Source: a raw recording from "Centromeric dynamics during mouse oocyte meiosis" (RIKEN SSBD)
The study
A collection of confocal time-lapses of mouse oocytes in meiosis, concerned with SUMO, PIAS ligases, Sgo2 and PP2A at centromeres, and with centromeric cohesion.

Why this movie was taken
It is one of several recordings of oocytes expressing tagged SUMO2, SUMO3 or UBC9, including a non-conjugatable SUMO3 (ga) form. By its folder name, this oocyte expresses SUMO3 in its conjugatable (gg) form. Green is the tagged SUMO; magenta is not named for this set and is probably H2B-mCherry (chromosomes). It is one of two recordings in the session, probably consecutive parts. No drug or other treatment is stated, and the meiotic stage at the first frame is not recorded. Single panel, 30 µm field, 0.085 µm per pixel; maximum projection of 10 planes 2.7 µm apart, so depth is lost. 112 frames, about 6.62 min apart, 0 to 734.4 min from the start of this recording; two frames are missing and black. Whole-field jumps are probably microscope re-centring. Images are smoothed, gamma 0.8, with one fixed contrast per channel for this movie, so a weak channel can show mostly background; bleaching is uncorrected. The recording was not chosen for what it shows and may be uneventful.

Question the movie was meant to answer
Where is tagged conjugatable SUMO3 relative to the chromosomes over time in meiosis, and does its distribution or level change?

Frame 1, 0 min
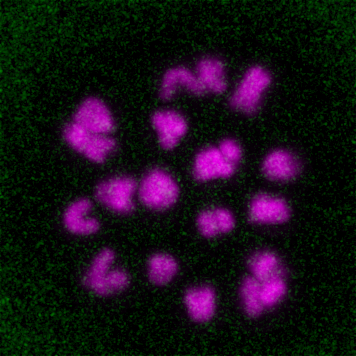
This is a mouse oocyte in meiosis, whose chromosomes (the probable H2B-mCherry signal) must be captured by spindle microtubules, aligned and divided very unequally to form a small polar body. In meiosis I, 20 bivalents, each a pair of homologues joined by chiasmata and by cohesion along their arms, align before separase cleaves arm cohesin. Sgo2 with PP2A protects centromeric cohesin so that sister chromatids stay together until meiosis II. SUMO3 is a small modifier that UBC9 and PIAS-type ligases attach to target proteins. The gg form keeps the C-terminal diglycine needed for attachment, so the tag can report conjugates as well as free SUMO, and the movie asks whether it gathers on chromosomes or centromeres.

The oocyte is in prometaphase I, roughly two hours after nuclear envelope breakdown: the companion recording from this position shows the breakdown and ends with nearly the same arrangement of bivalents. They are condensed into compact, V-shaped and lobed bodies, some overlapping in projection, scattered over about 20 µm. Tagged SUMO3 is faint. It is strongest in the outer cytoplasm, perhaps because a forming spindle excludes it from the middle, while the bivalents carry slightly more than the space between them, with a few weak specks but no clear centromeric pattern. This may be a remnant of the bright nuclear pool that disperses at breakdown, and it need not be conjugated, because the non-conjugatable ga form leaves a similar faint excess at this stage.

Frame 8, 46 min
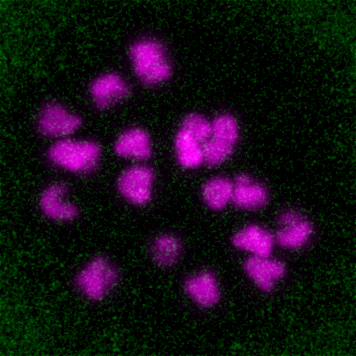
The bivalents are still being moved around without forming a plate, as expected in prometaphase I. Several upper bivalents travel roughly 5-9 µm in 46 min, while those at the lower left hardly shift, so this is not simply drift or rotation of the whole set. Four central bodies go from a loose row to a tight group, and the overlapping ones at the lower right come apart. The lower-left V closes into a compact body, most likely by turning relative to the view.

Microtubules and motors are probably shuffling chromosomes over a forming spindle; in mouse oocytes, stable kinetochore attachment is known to take hours. No homologues visibly separate, as expected while chiasmata and arm cohesion hold.

Tagged SUMO3 stays higher in the outer cytoplasm and low around the chromosomes. Its faint excess over the bivalents falls by about half while their H2B signal holds steady, so a small residual chromatin pool is probably still dispersing, although signal this close to the display floor is hard to measure. The specks over chromatin do not persist as centromeric foci.

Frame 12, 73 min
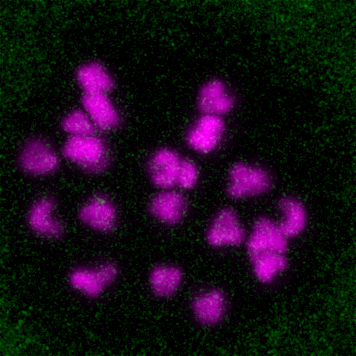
The bivalents are still in prometaphase I and change neighbours without gathering into a plate. The large uppermost body resolves into two compact bivalents, most likely two that had overlapped in depth rather than homologues coming apart. They move about 5 µm toward the left group over 27 min and end in a short chain. The tight central cluster also loosens: two of its bivalents shift outward early, while others regroup nearer the middle. Bivalents along the lower edge shift less.

Such slow, uneven movement probably reflects microtubules and motors repositioning chromosomes on a young spindle, where kinetochore attachments are still temporary, although turning of the spindle could carry some neighbours together. The lower-left bivalent opens into a V again, supporting the earlier reading that it had turned in view.

Tagged SUMO3 remains low around the chromosomes and higher in the outer cytoplasm. A faint speck on one left-hand bivalent appears only in the current frame, so it is not evidence of centromeric enrichment.

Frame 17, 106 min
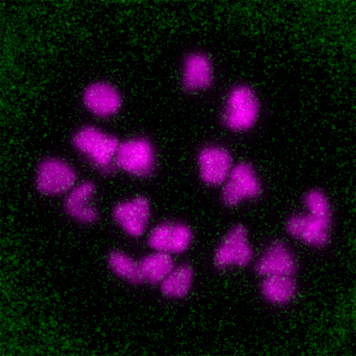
The bivalents are clearing the middle of the group and collecting in an irregular ring, still well short of a plate. The central cluster splits early: one two-lobed bivalent moves away and pairs with a right-hand neighbour. The other two stay central until about 99 min, then move roughly 3 µm to join the lower group in about 7 min. On the right, one bivalent leaves its partner for the curved bivalent, and the partner pairs with another below. One from the left chain moves inward, so the clearing is not a uniform expansion.

In other mouse oocytes, prometaphase I bivalents are pushed to the spindle surface and form an equatorial belt before stable biorientation. This may be such a belt forming, seen obliquely or along the spindle axis, but the spindle is unlabelled. The partner changes look like whole bivalents moving, not homologues separating.

Tagged SUMO3 is unchanged, with no persistent chromosomal or centromeric focus.

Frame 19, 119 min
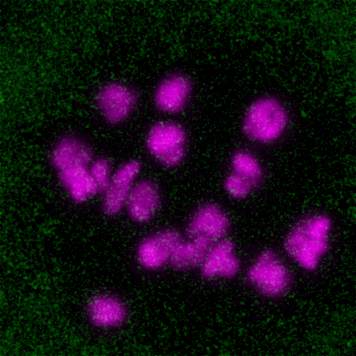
The bivalents are still in prometaphase I, and the open ring seen at 106 min is being remodelled rather than settling into a stable belt, so the belt reading remains tentative. One bivalent from the lower group separates from its neighbours and moves outward, about 2.5 µm in the last 7 min. Over the interval, a left-hand bivalent moves inward and an upper one shifts toward it, making them neighbours. On the right, a pair parts and one member probably joins the lower cluster.

These opposing paths cannot come from drift alone. They probably reflect microtubule forces acting on bivalents individually, with attachments still changing, though projection hides movement in depth. A slender, waisted body emerging in the left group was probably hidden behind a neighbour; its waist fits a bivalent seen side-on, so it is not evidence of homologue separation.

Tagged SUMO3 shows no lasting chromosomal or centromeric focus and remains slightly higher in the outer cytoplasm.

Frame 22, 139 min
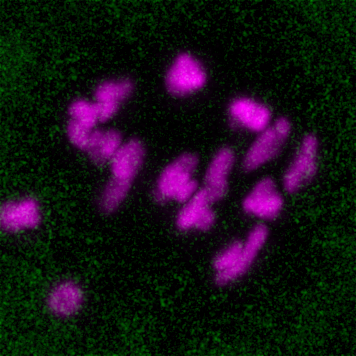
Several bivalents now seem to be coming under tension along a shared axis, which suggests the spindle is becoming bipolar. Two or three slender bodies lie parallel at 126 min. By 139 min about half a dozen, across the centre, left and right of the group, share a similar tilt, the longest about 5 µm against roughly 3 µm for compact ones. Bivalents could turn side-on independently, but would be unlikely to line up so consistently. Microtubules probably pull homologous kinetochores toward opposite poles while chiasmata and arm cohesion resist. This need not mean stable biorientation.

Alignment is incomplete: some bivalents remain compact, and one appears to leave the left group between 119 and 126 min, joining another outlier, perhaps nearer a pole. No two sets of homologues separate, so this is not anaphase. The common tilt weakens the earlier idea of an axial view, unless the spindle has since turned.

Tagged SUMO3 shows no persistent focus on the stretched bivalents or their tips.

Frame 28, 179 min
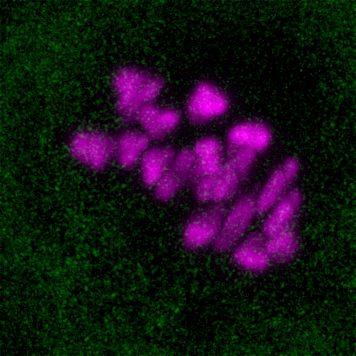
The bivalents are congressing: a scattered set is becoming a loose band that is probably the start of a metaphase I plate. Both outliers are brought in. One travels about 7 µm to join the nearest end of the group by about 165 min. The other barely moves at first, then covers about 5 µm between 152 and 159 min and reaches the group by 165 min. This late burst suggests motor-driven transport after a change in microtubule attachment, and fits the earlier guess that the outliers lay nearer a pole.

Most slender bivalents now lie across the band, as expected if homologous kinetochores are pulled toward poles on either side, so the spindle is probably bipolar and seen from the side. The band is still ragged, and two compact bivalents sit on its edge. The very long body at 172 min is two bivalents nearly end to end, not homologues separating.

Tagged SUMO3 still shows no chromosomal or centromeric enrichment. Its low zone extends beyond the band, consistent with exclusion by the unlabelled spindle.

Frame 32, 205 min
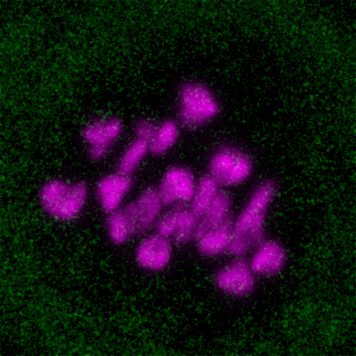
The band does not settle into a metaphase I plate. It tightens by 185 min, then loosens as individual bivalents leave its edges, so the "start of a plate" reading at 179 min was premature. A compact bivalent on one flank pulls about 1 µm further from its nearest compact neighbour between 192 and 198 min. On the opposite flank, another probably moves out 2-3 µm in the last 7 min. The V-shaped bivalent at one end also becomes more isolated, while a slender one emerges from the overlapping group beside it.

Slender bivalents in and near the band mostly keep their shared tilt, so a bipolar spindle still probably holds them under tension. The compact outliers may lack stable biorientation and still be changing attachments. Some tilting of the spindle in depth could also broaden the band. No coordinated separation of homologues is visible.

Tagged SUMO3 remains low in and beyond the band, without persistent foci on chromosomes.

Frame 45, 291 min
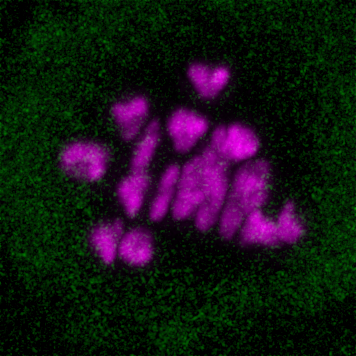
The bivalents are sorting into two groups: a core under tension on a probably bipolar spindle, and several that remain unaligned. By 291 min about half a dozen slender bivalents lie side by side with a shared tilt across the band, a more orderly row than at 205 min, supporting the side-on spindle reading.

The flanks still exchange members. Two lower-right outliers join the band by 232 min. On the upper flank, two bivalents meet, then probably swap roles: the former outlier reaches the band by 278 min, while its V-shaped neighbour stays out. Another leaves the left group by 251 min and settles beside a persistent outlier, and a compact central bivalent shifts outward 2-3 µm in the last 13 min. Probably some kinetochore attachments are stabilised by tension while others are released and remade.

No homologues separate. Tagged SUMO3 remains low around the whole set, without persistent foci, even on the aligned bivalents.

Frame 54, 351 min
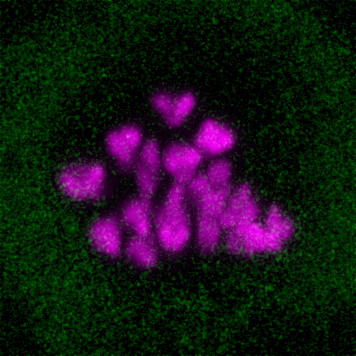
The bivalents under tension change direction together, which is better explained by a turning spindle than by chromosomes reorienting one by one. The slender core bivalents first lean over to a shallower shared tilt, from about 60° to 52° by 304-311 min, then swing back past their 291 min angle and stand nearly upright and almost parallel, near 79°, by 344-351 min. Their near-common rotation supports the idea that a bipolar spindle holds them, although the spindle is unlabelled.

Congression makes little net progress. The V-shaped outlier moves about 2 µm closer to a flank neighbour but stays some 9 µm from the middle of the core, and several compact bivalents still sit outside the band. The lower-left pair parts by about 2 µm before 304 min, and its inner member later meets the end of the band, so attachments there are probably still changing. The teardrop-shaped central body at 344-351 min is a slender bivalent overlapping a compact one.

No homologues separate. Tagged SUMO3 keeps its low zone around the set, with no persistent foci on chromosomes.

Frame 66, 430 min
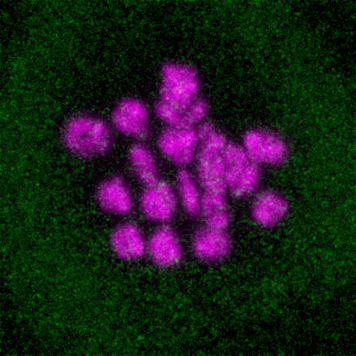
The bivalents spread into a round group of many compact bodies with a few stretched ones, which probably means that a still imperfect band is turning its face toward the view rather than breaking up. From 351 to 430 min the group changes from about 15 by 21 µm, measured along and across the stretched bivalents, to about 18 by 18 µm. Bivalents pulled along a spindle axis that points toward the viewer would look round, although some may truly have lost stable attachment. On the upper flank, a compact bivalent passes its V-shaped neighbour between 364 and 377 min, shifting about 4 µm relative to it, and remains the outermost. The lower-right cluster resolves into two bodies that move about 5 µm apart, mostly after 417 min. Each is the size of a whole compact bivalent, so these are probably neighbours parting, not homologues separating.

A thin central bivalent stays elongated from 377 min and finally shares its tilt with another, so a bipolar spindle probably still pulls on some. In other mouse oocytes, bivalents in the inner part of the spindle equator stretch earlier than those in its outer part [PMC12457643], which would fit this stretched core and compact rim. The left outlier shows a clear central hole at 377-397 min, fitting a ring bivalent held by two chiasmata and supporting meiosis I.

With no anaphase after seven hours, the spindle checkpoint may be holding back separase. Tagged SUMO3 fills in around the set, and by 430 min the bivalents are slightly brighter than the space beside them, though without foci that can be followed.

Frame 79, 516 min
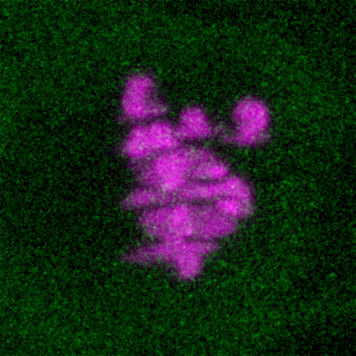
The chromosome set probably turns so that a metaphase-like band, still imperfect, is now seen nearly edge-on. From 430 to 457 min the slender bivalents swing together from steep to diagonal. Between 476 and 503 min their axis swings on, and by 516 min they lie across a set that has narrowed along them from about 18 to 13 µm but stays about 17 µm long. The upper outliers do not circle round with them, so the spindle probably tips in depth rather than rotating flat, though some real congression may contribute. More bivalents look stretched, some with tapered ends, as if microtubules pull their kinetochores poleward. No gap divides homologue sets, so anaphase is not established. Three compact bodies remain beyond the band's upper end.

Tagged SUMO3 now gathers on the bivalents, its first recurring chromosomal pattern. From about 437-443 min roughly 10-20 small foci lie on them in most frames, where one or two would be expected from the noise of the cytoplasm, and a weaker haze covers the chromatin. Some foci sit at the ends of slender bivalents, others along their bodies, so not all can be assigned to centromeres; single foci are hard to follow between frames. H2B brightens only slightly, so bleed-through does not explain this. SUMO3 is also rising around the set as its low zone fills in, so shallower depth may help to reveal a pool that was too weak to see, but recruitment to the chromosomes probably contributes.

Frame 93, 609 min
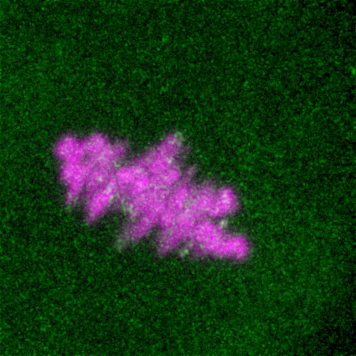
The bivalents complete most of their congression. By 529-549 min many stretched bivalents lie parallel across a diagonal band, which turns further as a unit, probably with the spindle. The last clear outlier closes in from 529 min and meets the band's edge by 595 min. By 609 min a ragged metaphase I plate is seen side-on, with compact bivalents still at its ends and flank. Homologue sets have not separated, so arm cohesion probably still holds.

The SUMO3 that gathered on the bivalents becomes easier to place: from 536-549 min small spots recur at tapered ends on both sides of the plate, above both the surrounding cytoplasm and a chromatin-wide haze. Mouse chromosomes are telocentric, so these pulled ends should carry the centromeres and kinetochores. SUMO3 is probably conjugated to proteins there, but which ones is unknown. The chromosomal excess about doubles between 516 and 609 min while H2B rises by about a tenth, so recruitment may be increasing, although stretching and a shallower depth may also reveal more of an existing pool. Two other oocytes of the session also gather chromosomal SUMO3 in the one to two hours before anaphase. Spots within the plate are harder to assign because bivalents overlap.

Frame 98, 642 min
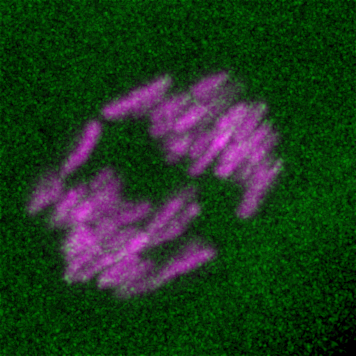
The oocyte enters anaphase I: within the 7 min after 635 min, one plate becomes two opposed chromosome sets, their centres about 11 µm apart. Separase has probably cleaved arm cohesin, freeing homologues to move poleward. Until 629 min the plate stays ragged; by 635 min its bivalents are more stretched and parallel, which could be the last tension before release or its first moments. Compact bivalents still sit at both ends then, so perfect alignment was not required; in other mouse oocytes too, the first division is not held up by rare misaligned bivalents [PMC3898714].

The separated bodies are slender rods trailing their arms, probably dyads whose sisters stay joined at centromeres protected by Sgo2-PP2A, though individual centromeres are not resolved. Two nearly end-to-end rods on one flank link the sets and may be late-separating homologues.

SUMO3 spots recur at bivalent tips through 635 min. At 642 min they are dimmer, but some signal remains at leading, poleward ends, and none gathers between the sets. One frame of a fast-moving set cannot show whether the pool itself has fallen, since motion and depth could dim it too.

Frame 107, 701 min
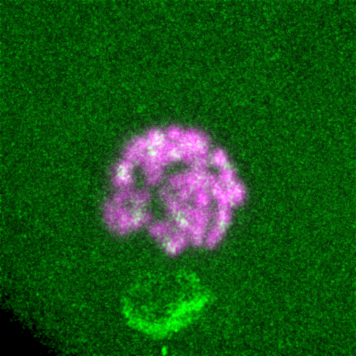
The oocyte moves from anaphase I into telophase I and probably toward meiosis II. The homologue sets move farther apart by 648 min, and one passes out of view toward the oocyte's edge, where the polar body should form. The retained set packs from long parallel rods into a compact body by 662 min, then a round rosette about 11-12 µm across, probably seen nearer end-on. Its dyads stay condensed with no nucleus, as expected when oocytes skip interphase.

SUMO3 rises on the dyads soon after anaphase onset. Spots brighter than any at metaphase appear by 648 min, and by 662-668 min the whole set stands out more strongly from the cytoplasm; the spots then persist through 701 min. They may mark clustered centromeres, but the dyads overlap too much to assign them. Cytoplasmic SUMO3 rises too, so shallower depth contributes, but the chromosomal excess grows proportionally more.

A new SUMO3 arc without chromatin appears faintly at 675 min on the side where the partner set left. It brightens strongly into a partly closed ring about 8 µm wide by 701 min. In two other oocytes of the session a SUMO3 band appears at the waist between oocyte and polar body after anaphase, so this is probably the midbody region seen obliquely. The timing fits the midbody cap of mouse oocytes, which is fully formed about an hour after anaphase onset [PMC10654508]. The band may hold SUMO conjugates on spindle remnants, though neither cytokinesis nor microtubules are visible here.

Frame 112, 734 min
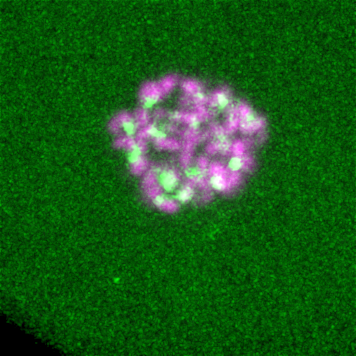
The retained dyads gather much more SUMO3 as they pass from telophase I probably toward prometaphase II. The small spots of 701 min become bright by 715-721 min, and by 734 min about a dozen foci, mostly 1-1.5 µm wide, sit on or beside separate chromosomes. Neither the H2B signal nor the cytoplasmic SUMO3 rises with them, so shallower depth alone is unlikely and local recruitment or conjugation probably increases. One focus per condensed body in several places fits pericentromeres. The larger foci may be centromere clusters or SUMO-rich bodies between chromosomes; no centromere marker settles this.

The packed dyads also loosen into a lobed group about 13 µm across, with no decondensation, perhaps as new spindle microtubules begin moving them.

The SUMO3 ring is strongest at 708 min, thins to an arc at 715 min and is gone by 721 min. It may be dismantled or de-SUMOylated, as the midbody cap of other mouse oocytes disappears by about 2.3 h after anaphase onset [PMC10654508]. However, in two other oocytes of this session the comparable band is still bright 65-80 min after anaphase, and here it vanishes within 13 min of its peak, so it may simply have left the imaged depth. Whether its SUMO3 moves to the chromosomes cannot be told.

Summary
In meiosis I, microtubules move bivalents until homologous kinetochores are pulled toward opposite poles, while chiasmata and arm cohesin resist. The companion recording of this oocyte places the first frame about two hours after nuclear envelope breakdown. From 0 to 119 min the scattered bivalents changed neighbours without aligning. From 139 min, slender bivalents sharing a tilt suggested bipolar tension. A core row stood out at 291 min, the group looked round at 430 min, and a band was seen nearly edge-on by 516 min. Turning of the unlabelled spindle probably explains much of this.

A ragged metaphase I plate was present by 609 min. Between 635 and 642 min homologue sets separated, probably because separase cleaved arm cohesin. The retained dyads, whose sisters are probably still joined by centromeric cohesin, packed together by 662 min without decondensing. They loosened by 734 min, probably entering prometaphase II.

Tagged SUMO3 began as diffuse cytoplasmic signal with a faint, fading excess on the bivalents. Small foci recurred on the bivalents from about 440 min, brightened on the dyads from 648 min and became large and bright by 734 min. A chromatin-free ring was present at 675-715 min.

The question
The movie answers this partly. SUMO3's distribution clearly changes: no persistent chromosomal foci before about 430 min, roughly 10-20 small foci on the bivalents in most frames from 437 min, often placed at their tips from 536-549 min, brighter spots on the dyads at 648-701 min, and about a dozen bright foci at 715-734 min. Tip position on telocentric chromosomes suggests centromeres, but no marker confirms it. The last rise is convincing, because H2B and cytoplasmic SUMO3 did not rise with it; the brightest foci reach the top of the display, so it is if anything underestimated. The earlier steps are less secure, since SUMO3 around the chromosomes also rises several-fold, through expression, depth or loss of the excluded zone. However, two other oocytes of the session also gain chromosomal SUMO3 before anaphase. Conjugation is untested at these late stages without the ga form.

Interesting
1. A SUMO3 ring about 8 µm wide, without chromatin, formed on the departed set's side (faint at 675, strong at 701-708, gone by 721 min). Two other oocytes show a SUMO3 band between oocyte and polar body, so it is probably midbody material; its timing fits the midbody cap known in mouse oocytes [PMC10654508]. Its loss is uncertain, because the band is still bright in the other two 65-80 min after anaphase. Test: co-image tubulin and a midbody marker in deeper stacks, and compare the ga form.

2. SUMO3 gathers on dyads in two steps after anaphase onset, at 648-668 and 708-734 min. The late foci are large, and some extend beyond the H2B signal. They may be clustered pericentromeres or SUMO-rich bodies between dyads. I am confident they accumulate, not where. Test: add centromere and kinetochore markers, and inhibit SUMO activation at anaphase.

3. Anaphase began within about 7 min although compact bivalents still sat at the plate's ends at 635 min. Checkpoint silencing may tolerate incomplete alignment, as in other mouse oocytes [PMC3898714]. I am fairly sure the plate was imperfect, but attachment is unknown. Test: image Mad2 with kinetochores and cold-stable microtubules, and inhibit Mps1.

